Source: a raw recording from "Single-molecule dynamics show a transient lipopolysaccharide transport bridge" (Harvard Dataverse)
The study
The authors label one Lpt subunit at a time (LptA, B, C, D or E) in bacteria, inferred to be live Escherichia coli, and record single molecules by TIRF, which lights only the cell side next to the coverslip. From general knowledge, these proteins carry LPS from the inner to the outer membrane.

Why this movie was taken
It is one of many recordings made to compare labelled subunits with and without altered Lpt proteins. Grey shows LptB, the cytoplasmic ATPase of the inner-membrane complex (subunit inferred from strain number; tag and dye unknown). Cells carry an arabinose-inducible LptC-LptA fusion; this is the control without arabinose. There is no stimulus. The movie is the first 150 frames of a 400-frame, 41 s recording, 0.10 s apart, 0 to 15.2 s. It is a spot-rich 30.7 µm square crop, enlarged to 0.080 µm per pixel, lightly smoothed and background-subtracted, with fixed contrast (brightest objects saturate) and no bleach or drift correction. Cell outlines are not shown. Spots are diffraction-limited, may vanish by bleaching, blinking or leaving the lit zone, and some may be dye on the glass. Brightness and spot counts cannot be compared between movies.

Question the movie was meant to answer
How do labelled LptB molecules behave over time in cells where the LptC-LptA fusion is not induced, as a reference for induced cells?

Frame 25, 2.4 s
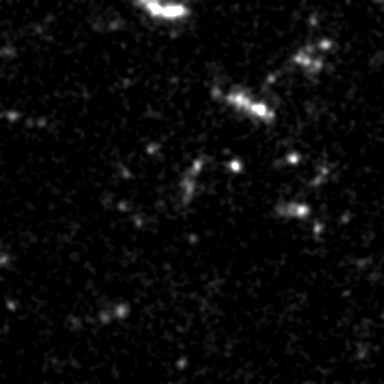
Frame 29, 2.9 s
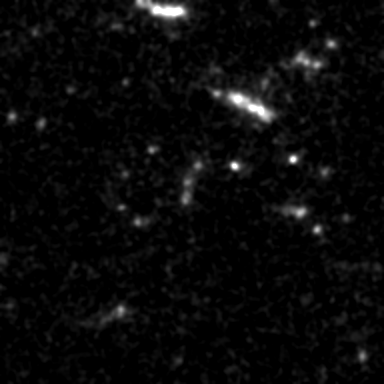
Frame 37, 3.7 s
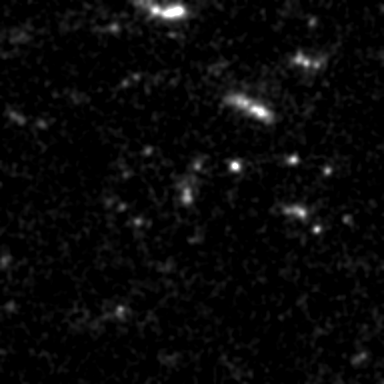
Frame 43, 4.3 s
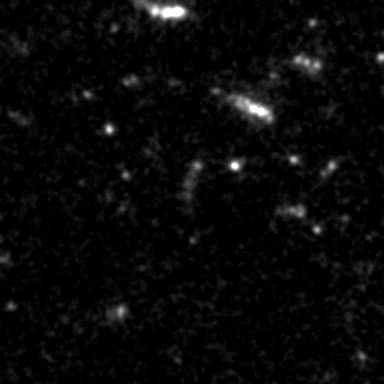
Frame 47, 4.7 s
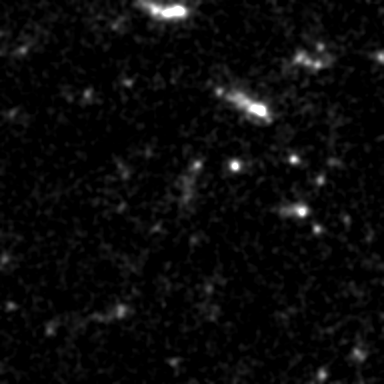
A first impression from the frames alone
LptB refocuses at almost the same point of the short cell many times, tighter than simple turning back at a pole predicts. Seen in frames: the end focus at 2.4, 2.6, 2.9, 3.9, 4.7, 9.1, 10.9, 11.2, 11.5 and 11.6 s returns to within roughly 0.1 to 0.2 µm of one point (by eye on the sheets), with a dim tail along the rod. From about 13.8 s the gathering lies roughly 0.3 µm further inward, including at 15.2 s. The notes left a binding site and the pole equally plausible. Inference: such repeatability, with a stable compact peak against a smeared bar, fits one fixed site visited repeatedly. That could be a held LptFG complex with LptB binding and leaving on a 0.1 to 0.5 s scale, or one blinking held label over a mobile pool. The late inward shift would mean the site moved or was replaced. LptB exchanging on a held LptFG would matter, because LptB motion would then not report the lifetime of the bridge.

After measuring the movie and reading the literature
Repeated LptB flashes, one fixed site undecided
In one short bacterium a bright LptB spot keeps reappearing near one end; the spots as a whole wander more than one fixed spot would, but the ten brightest are tight, so moving molecules in a brighter cell end and a fixed site seen against moving molecules cannot be told apart.

LptB is the ATPase of the LPS export machine. The first reader proposed that it returns to one fixed partner at one end of a short cell.

Tests the claim needs: foci no wider than a fixed spot; foci tighter than moving molecules give; unit intensities and exponential stays; and the pattern depending on LptF or LptG. The first came out against for all foci and weakly for the brightest. The second is undecided. Unit intensities were not seen and stays were too few to fit. The last cannot be run here.

The gathering is real in this one cell: 23 of 150 frames, 9 runs, and all 35 strong-excess frames at the same end. Light is added while the tail keeps its level, and memory fades within about 0.4 s.

All foci together are too wide for one point: 120 x 91 nm against 55 x 47 nm for a fixed spot injected into the same cell, reached in 0 of 5,000 resamples. Separate visits differ more than consecutive frames. Yet the ten brightest scatter by only 65 x 55 nm.

Simulated mobile molecules with no site, one end nearer the glass, reproduce the scatter, frame-to-frame steps and persistence of all foci. They fail on the brightest: 0 of 107 runs were as tight. A fixed site with 12 mobile molecules does the reverse: its brightest are as tight in 71 of 108, but all foci are as wide in 0 of 54. A steeper tilt without a site matches both in 3 of 81, a weak site in a larger pool in 2 of 95. These do not separate. The models were adjusted to the data, and the mobile model's tail is a little too dim and steady.

The late inward move rests on broad gatherings and one compact frame, 150.

Processing could contribute. The movie is a projection of a thin lit layer: each frame averages 100 ms, depth becomes brightness, and height changes look like gathering. Smoothing widens spots; 14 frames clip in this cell, mostly the brightest foci; the excerpt is 150 of 400 frames, and spot-rich areas were chosen.

Recurrent foci appear in 5 of 5 other movies, 113 places, with and without the fusion; 8 of 113 are within 60 nm. No cause was tested there.

The source paper could not be read. The nearest opened work is confined TonB and FepA diffusion; what is left as new is one cell's description.

Commitment: mobile molecules at a brighter end, about 50%; fixed site or held label in a mobile pool, about 25%; small domain, about 14%.

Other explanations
1. A fixed site or held blinking label plus a large mobile pool: about 25%. For: the 10 brightest foci are tight; in 71 of 108 fixed-site plus 12 mobile runs they were as tight or tighter on both axes. A weak fixed site plus 18 molecules matched tight bright foci in 22 of 95 runs and both features in 2 of 95, no better than 3 of 81 for the steep tilt without a site. Against: fixed site plus 12 molecules was as wide as the real cell on both axes in 0 of 54 runs.
2. A fixed site on a quiet or level pool: about 3%. Quiet bar: 22-36 x 18-25 nm, tail SD 3.4-3.9 versus 7.0. Level pool of 5: tail SD 12-18.5, hot-frame SD 388-621 nm versus 147.
3. A domain of about 100 nm, or several sites: about 14%. For: all-foci scatter matches (median 105 x 86 nm; at least as wide on both axes in 8 of 54). Against: the brightest foci are too wide; both axes as tight in 2 of 108.
4. Free diffusion in a level, evenly lit rod: about 2%; hot-frame SD 387-631 nm.
5. Second cell, debris, drift or clipping: about 6% together; no outline to exclude overlap.

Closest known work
Nearest opened: PMC5147803 (passages): single TonB and FepA in live E. coli show confined diffusion, radii 0.266 and 0.180 um, with simulations of curvature and exposure. Same: an inner-membrane protein kept in a small patch and the need to simulate geometry. Different: tracked single molecules, not repeated LptB gathering. Left as new: only the description of repeated LptB gathering at one end in one cell; no mechanism.
PMC11898776 (passages): LPS transport is lacking at poles although LptD remains there; mildly against an active bridge if this end is a pole. No LptB dynamics.
PMC6120080 (passages): mobile and static fractions and microdomains of B. subtilis membrane proteins; other proteins.
PMC12738788 (passages) and PMC13742822 (short entry): nothing on LptB exchange in cells.
PMC11458178, PMC6744409, PMC8727689, PMC9972910: abstracts in search lists only, not opened.

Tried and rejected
First crop missed the cell because of the sheet label offset; corrected in checks. Two reference guesses in a check ('bright', 'right') missed their spots and were not used. Level-rod diffusion rejected. Steep tilt alone left the tail too dim (mean about 19-21 versus 45), hence the added bar. My first draft said that a fixed site was excluded and that the cell hardly saturated; larger repeats and the brightest subset contradicted both, so both are withdrawn. On-times were not fitted (9 runs). Intensities show no clean unit: focus amplitudes 115-194, and clipping affects the upper end.

